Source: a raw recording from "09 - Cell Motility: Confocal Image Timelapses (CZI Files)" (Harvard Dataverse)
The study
Cells inside hydrogels were filmed by confocal timelapse for motility under three conditions, Control, Stiff and CondMed (conditioned medium), with three gels each. The set has 107 movies in four windows: 2-12, 15-24, 37-45 and 65-74 h. The record does not name the cells or define time zero; a related deposit from the same lab uses human lung fibroblasts in PEG hydrogels, so these are probably fibroblasts. Gel stiffness values are not given.

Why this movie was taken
It is one routine recording of the set (Stiff, Gel 1, Image 2), not chosen for any event. Red is a constitutive reporter used for cell tracking, shown as a maximum projection of 27 planes 5.67 µm apart, smoothed, background-subtracted and with faint signal cut off, so dim cells may be missing and depth movement is lost. Grey is brightfield, middle plane only, used to track gel drift, which is not corrected here: shared displacement of the whole field is not cell migration. 10 frames, 1 h apart, 15 to 24 h; about 7 appear distinct. 0.624 µm per pixel, 1024 × 1024 pixels. One contrast for the whole movie, not comparable with other movies.

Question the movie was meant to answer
Do the cells change position or shape relative to the surrounding gel over this window, and if so, how?

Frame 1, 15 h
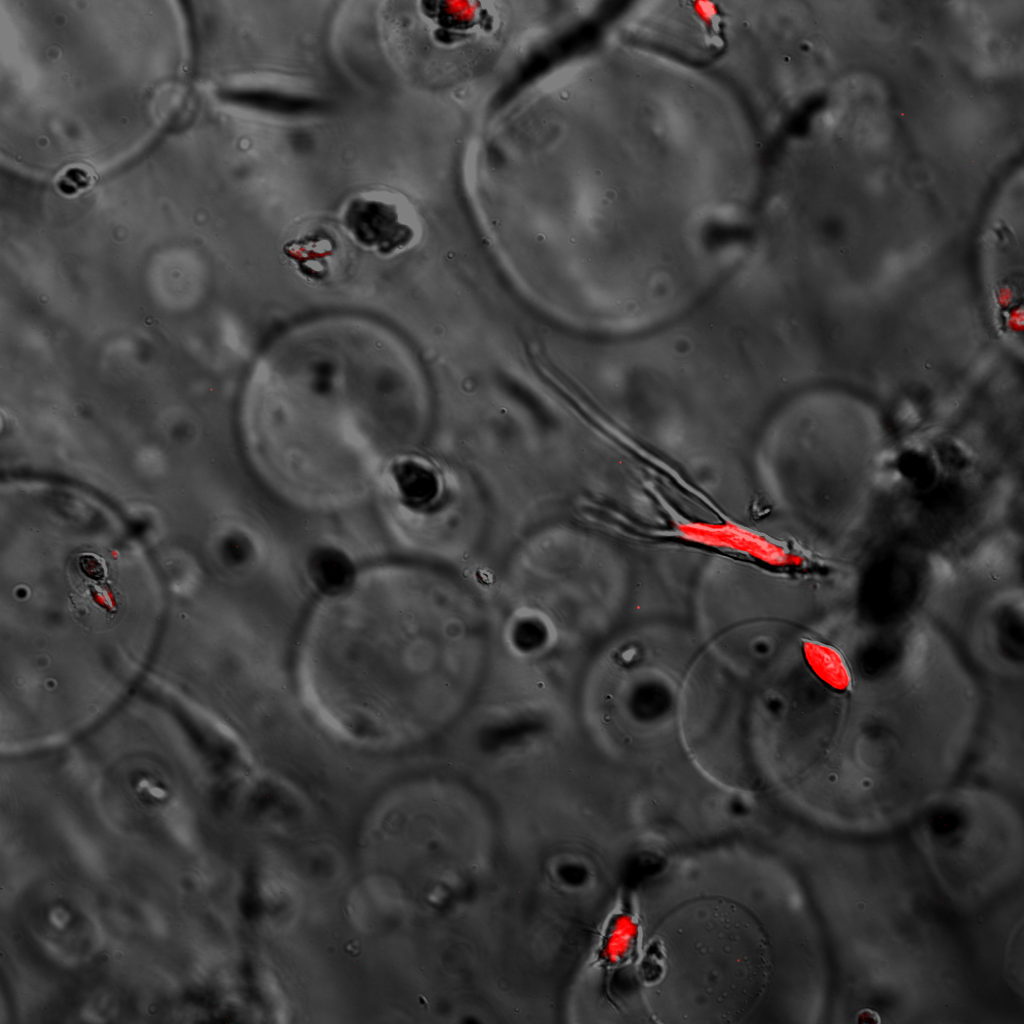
These cells, probably lung fibroblasts, are enclosed in a stiff hydrogel, where moving means getting through a mesh much finer than the cell. In other 3D gels, fibroblasts do this by extending actin- and microtubule-based protrusions, gripping the matrix through integrins, cutting it with proteases if it is degradable, and pulling the body forward by actomyosin contraction. A stiffer, denser network usually resists this, so the film asks whether cells still move or reshape relative to the gel.

At 15 h the population is mixed. One cell is strongly polarised: its reporter-filled body, roughly 80 µm long, joins several thin branches at one end, the longest reaching about 160 µm, and ends in short, ragged processes at the other. The branches lack visible reporter, so they may be processes too thin to pass the signal cutoff, or channels the cell opened in the gel. Its neighbour is a compact, smooth spindle without visible branches, lying along a rounded boundary, and a third cell bears fine spikes. Several granular, clumped bodies with patchy reporter are probably dying cells or debris. The large round outlines are probably voids or spherical domains in the gel, giving cells interfaces to follow. Direction of travel cannot yet be judged.

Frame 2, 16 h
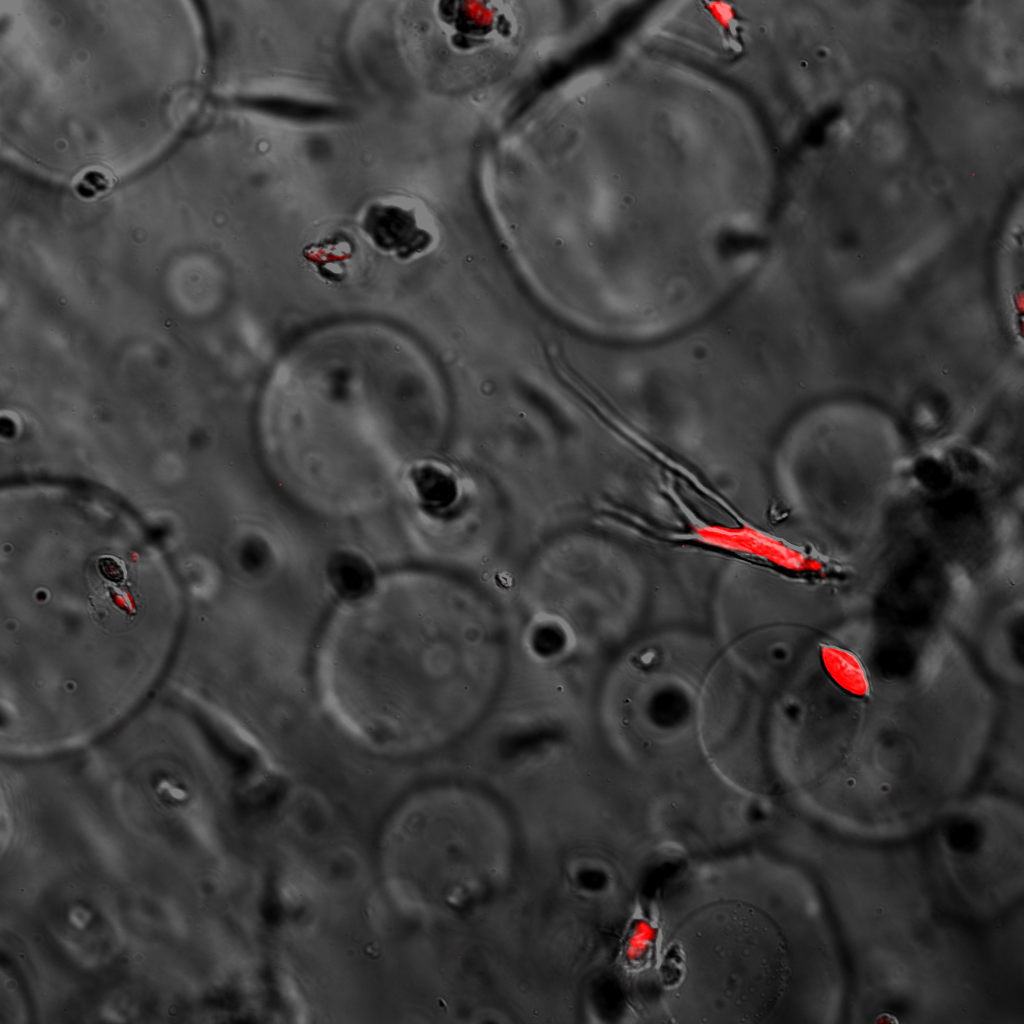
The reporter-bearing cells make almost no headway through the gel in this hour. The field shifts by about 12 µm, and the polarised cell, the spindle and the round boundaries shift together, so this is drift, not migration. Relative to nearby landmarks, both cells stay within a couple of micrometres. The polarised cell keeps its body length, its ragged end and the full reach of its long branch; a retracting process would have shortened. Adhesion and contraction may be balanced against a network that yields slowly, but an empty channel would look just as stable. The spindle keeps its smooth outline and still lies along the same boundary, with no sign of new protrusions.

The spiny cell is the possible exception: its fine spikes are less distinct, its reporter-filled body looks slightly narrower, and a dark, blurred body now lies beside it. Spike withdrawal is possible, but a focus change in the single brightfield plane could also hide them.

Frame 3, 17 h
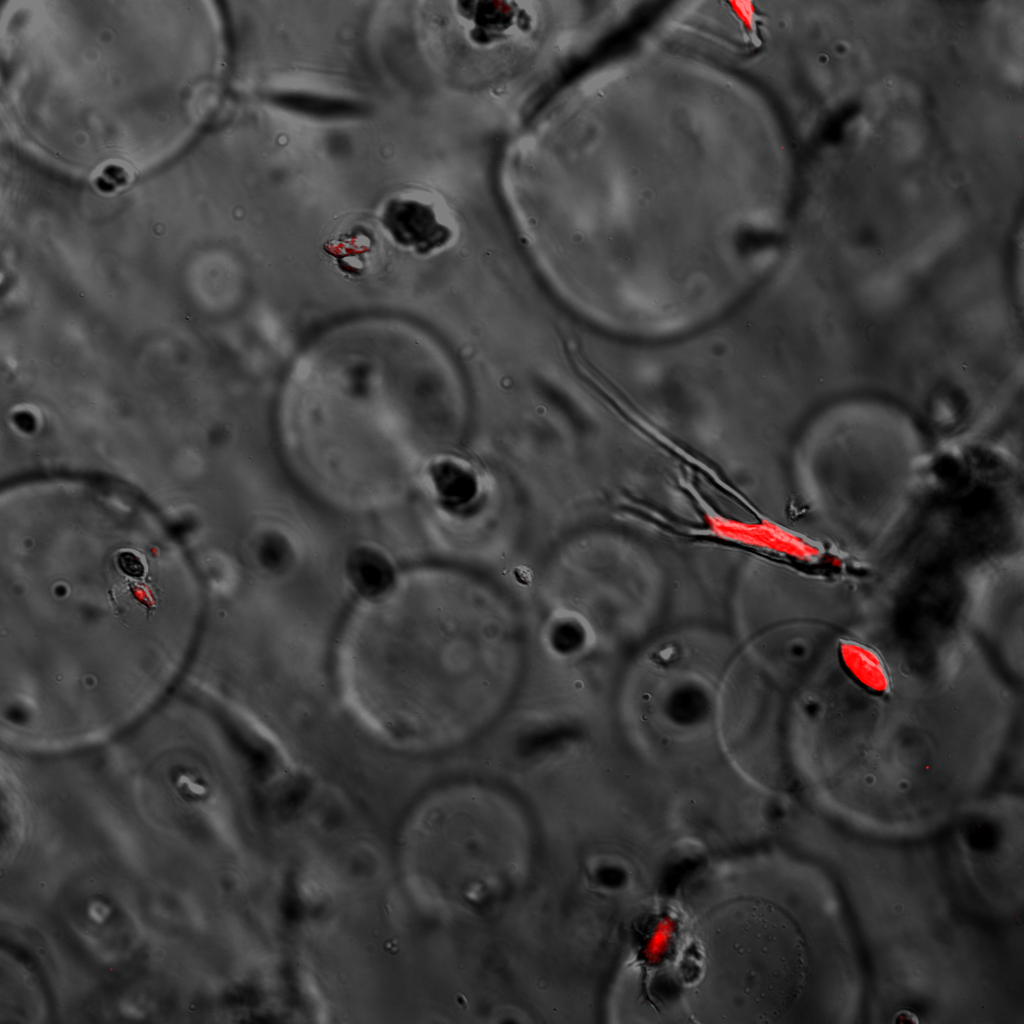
The polarised cell's reporter shifts toward its branches for the first time, while the cell's own outline stays put. After subtracting another roughly 12 µm of shared drift, the reporter-filled front reaches about 3-7 µm closer to the branch junction, depending on how dim an edge is counted. The continuous rear draws back by about 15 µm from the ragged end, leaving a separate, dimmer patch behind. The branches and the ragged outline hold their places in the gel to within half a micrometre. Cytoplasm may be flowing inside an existing path, with actomyosin squeezing the rear, which would make the branched end the front. However, inert specks near the cell also begin to change focus, so the gel is probably shifting in depth; a cell lying at a slant would then lose its rear and reveal more of its front without moving. The trailing patch could be a thin tail, a shed fragment or the first part of the rear to fade from view.

The spindle again stays put with a smooth outline. The spiny cell shows its fine processes again, while its body looks darker and its reporter becomes smoother and softer-edged rather than narrower. This looks like a different depth of the same cell, though rapid withdrawal and regrowth of spikes remains possible.

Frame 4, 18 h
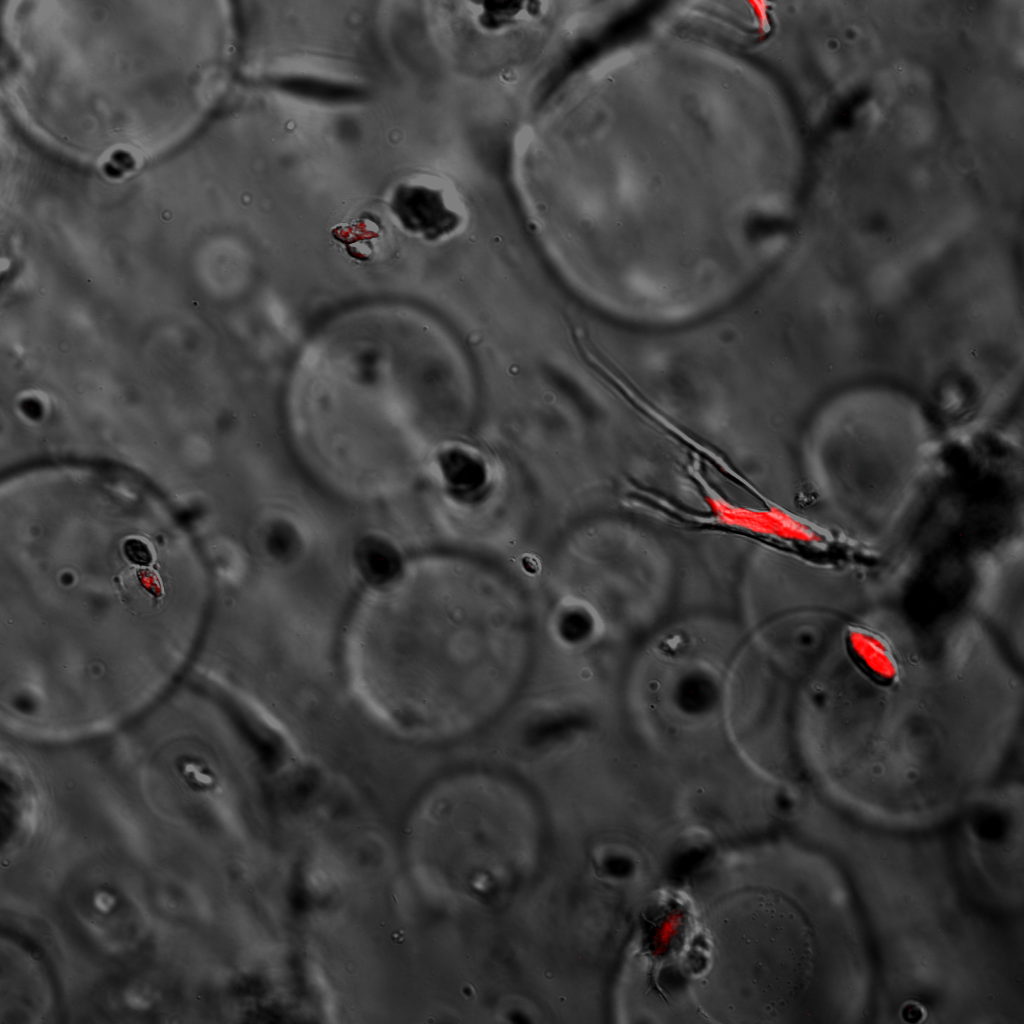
The polarised cell's reporter creeps on toward the branches, but it is increasingly doubtful that the cell is moving. After removing about 9 µm of shared drift, both the front and the rear of the reporter-filled body lie roughly 4-5 µm farther that way. The long branch, lower branch and ragged end stay fixed to within half a micrometre. The fine brightfield detail moves with the reporter: the fork region sharpens while the rear of the cell blurs. Contents streaming through an established path could look like this, but inert specks in the gel are also passing into or out of focus, so a slanted cell carried through the imaged depth is the simpler reading. The trailing reporter patch has gone, either drawn into the body or lost from view. The front now tapers into the short middle branch, and a faint reporter speck appears in the long one. If real, it suggests that branch holds cytoplasm rather than being an empty channel.

The spindle stays in place, and its reporter shrinks and softens at the edges inside an almost unchanged outline, which fits lost depth as well as true shrinkage. The spiny cell keeps its processes while its reporter falls by more than half. At the field's edge, another cell's reporter reaches about 14 µm farther into a tip that was already outlined; this too may be a change of depth rather than an advance.

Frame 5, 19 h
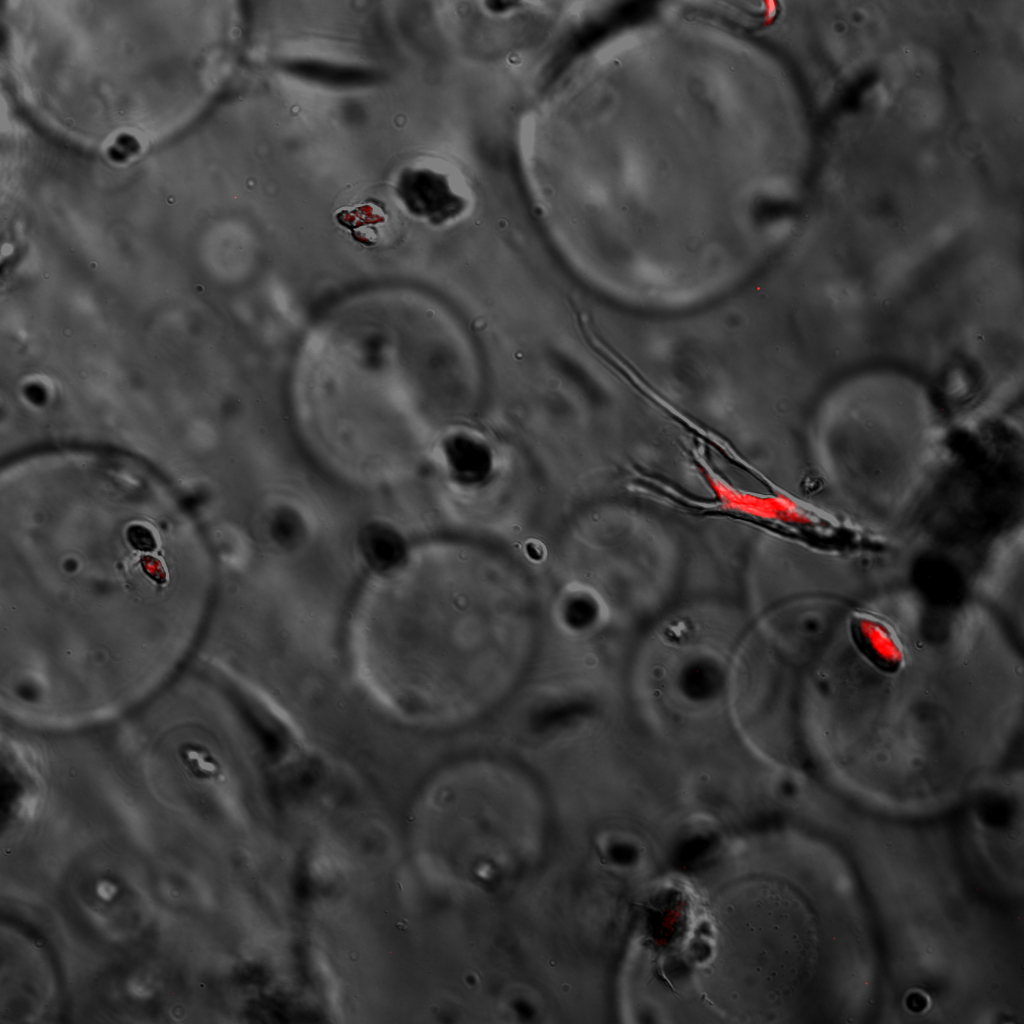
The polarised cell's reporter now extends clearly into the short middle branch. After subtracting about 9 µm of shared drift, the reporter-filled front lies roughly 4-11 µm farther in, narrowing to a faint point whose reach depends on the cutoff, while the rear edge comes forward by about 8-10 µm and trails a faint tail. The branch outlines and ragged end still hold their places in the gel. Cytoplasm pushed by rear contraction into a process anchored ahead could do this. Yet the rear of the cell keeps blurring as the fork and middle branch come into sharper view, and inert specks are still changing focus. A slanted cell sinking or rising through the imaged depth would give the same sequence, so commitment to this branch is not shown. A faint reporter streak appears again in the long branch, about 10 µm farther out. This supports cytoplasm in that branch, though it is close to the cutoff.

The spindle's outline stays fixed while its reporter becomes blurred and retreats to the thick middle of the cell, as expected if it is leaving the focal range, though dimming could look similar. The spiny cell is almost dark, perhaps also lost in depth, or losing viability. The cell at the field's edge makes no further advance.

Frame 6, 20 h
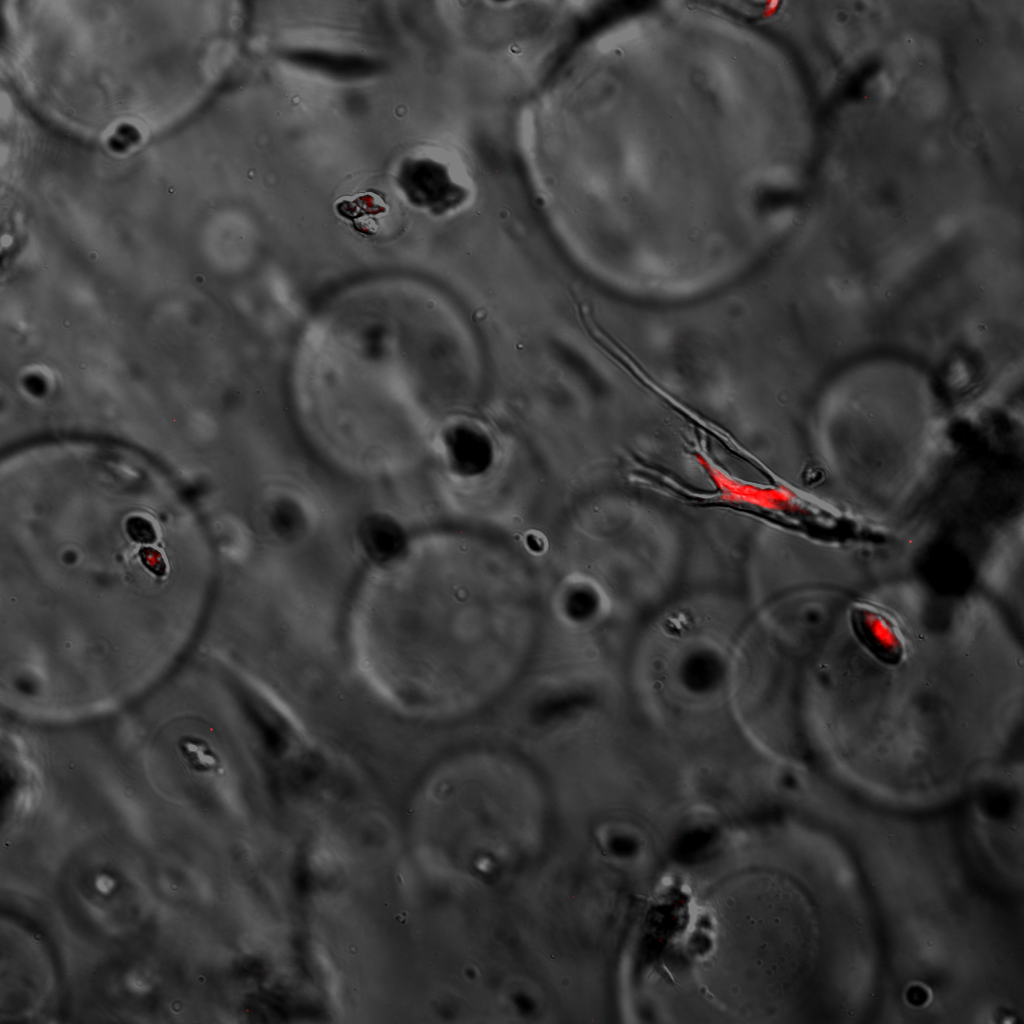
The polarised cell's reporter keeps shifting into the short middle branch, only slightly more slowly overall. After subtracting about 5.5 µm of shared drift, the centre of the reporter-filled body moves about 5 µm, against 6 µm in the previous hour. The faintest front edge gains only about 4 µm, but the brighter part of the branch fills in behind it; the faint tail shortens by about 4 µm while the brighter rear draws back by about 12 µm. These edges depend too much on brightness to show the body meeting resistance, and with no nuclear label a jammed nucleus cannot be inferred. The branch and rear outlines again hold still. The gel's sideways drift is easing and inert specks are still changing focus, so the reporter's shift may again follow a slow change in depth rather than locomotion. The faint reporter speck in the long branch stays close to the cutoff, giving no sign of steady filling.

The spindle's reporter contracts to a blurred core within an unchanged outline, the spiny cell's signal almost disappears, and a small rounded cell also dims. Loss in several separate cells while the specks change focus makes a shared shift in depth likelier than the spindle actually shrinking. Separate declines in viability remain possible.

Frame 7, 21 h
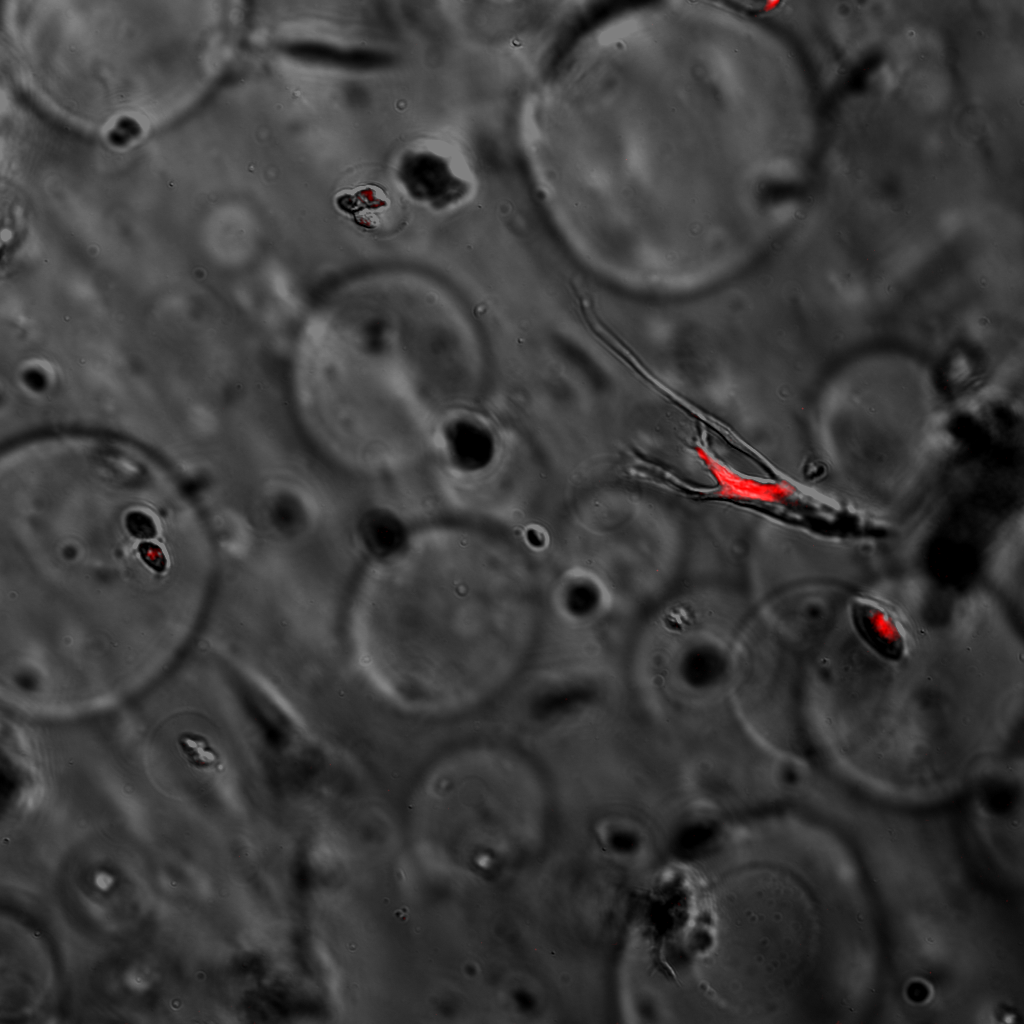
The polarised cell's reporter front has almost stopped in the short middle branch, but there is no good evidence that the cell is jammed there. After subtracting about 3-4 µm of shared drift, the front gains only about 1 µm and the bright rear about 2 µm, while the faint tail disappears over about 10 µm. Because of that loss, the centre of the signal still shifts about 5 µm, as in the hour before. Faint reporter also shows at the base of the lower branch, and the body now has the shape of the fork itself. Cytoplasm bunching behind a narrow entrance could explain this; so could the fork coming more fully into the imaged depth as the rear leaves it, with the shift slowing as the gel settles.

Behind the reporter, the cell's outline persists for roughly 50-60 µm at its former width, but blurred and without fine detail. It may be an emptied track held open by the stiff gel, or simply the rear of the cell out of focus. The unchanged ragged end favours the second reading without proving it.

The spindle's reporter core shrinks again inside its fixed outline. The spiny cell's reporter is now undetectable, although its brightfield form remains; neither shows migration.

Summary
In this stiff gel, one branched cell's reporter shifted along a path that already existed, but its outline never moved, and the shift may not be migration at all. Such cells, probably fibroblasts, usually anchor protrusions through integrins and use actomyosin to bring the body after them; neither is labelled here. At 15-16 h the polarised cell held an ~80 µm reporter-filled body behind several branches. From 17 h the reporter left the ragged rear and moved toward the fork, entering the short middle branch by 18-19 h. Its centre shifted about 9 µm in the first hour of movement, then 5-6 µm per hour to 21 h, and about 3 µm per hour or less to 24 h. Throughout, its branches and ragged end stayed within about 1 µm of their places. Over the same hours the gel drifted and shifted in depth: inert specks changed focus, the cell's rear blurred while its fork sharpened, the spindle's reporter faded to a blurred core, and the spiny cell's vanished. A slanted cell carried through the imaged depth would look much the same.

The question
Mostly unresolved. With sideways drift removed, the polarised cell's reporter front lies roughly 25-30 µm and its rear about 40 µm farther along between 15 and 21 h, with only a few micrometres more by 24 h. Yet the cell's outline does not change position, so this is either contents moving inside a fixed shape or a change in the depth being viewed. The shift follows the focus change of inert specks almost exactly over time, which favours depth. Against this, the projection should span about 150 µm, enough to hold a cell seen in the middle plane, so real flow of contents cannot be excluded. The spindle and spiny cell do not migrate measurably, and their reporter losses need not be shape changes. The edge cell's brief advance at 18 h has the same ambiguity. One ambiguous case cannot show what stiffness does.

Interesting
First, the branches neither advanced nor retracted for nine hours. They may be firmly anchored processes or channels the gel holds open, so that making a path and moving along it are separate steps. I am confident of the stillness, less of the cause. A membrane dye with a fluorescent gel would separate process from channel.

Second, reporter and sharp brightfield detail moved together along the cell. Either cytoplasm really streamed toward the fork, or the cell is tilted and the view moved through it; I favour the second, moderately. The original stacks would decide this by registering depth to specks fixed in the gel. If flow is real, a nuclear label and myosin inhibition would test what drives it.

Third, the spindle and spiny cell lost most of their reporter. One Control and one conditioned-medium movie over the same hours, both with little drift by comparison, show no sustained loss, so ordinary bleaching is unlikely if exposures match. Depth is the leading explanation; declining viability remains possible. A viability dye and depth-corrected, unthresholded stacks would distinguish them.

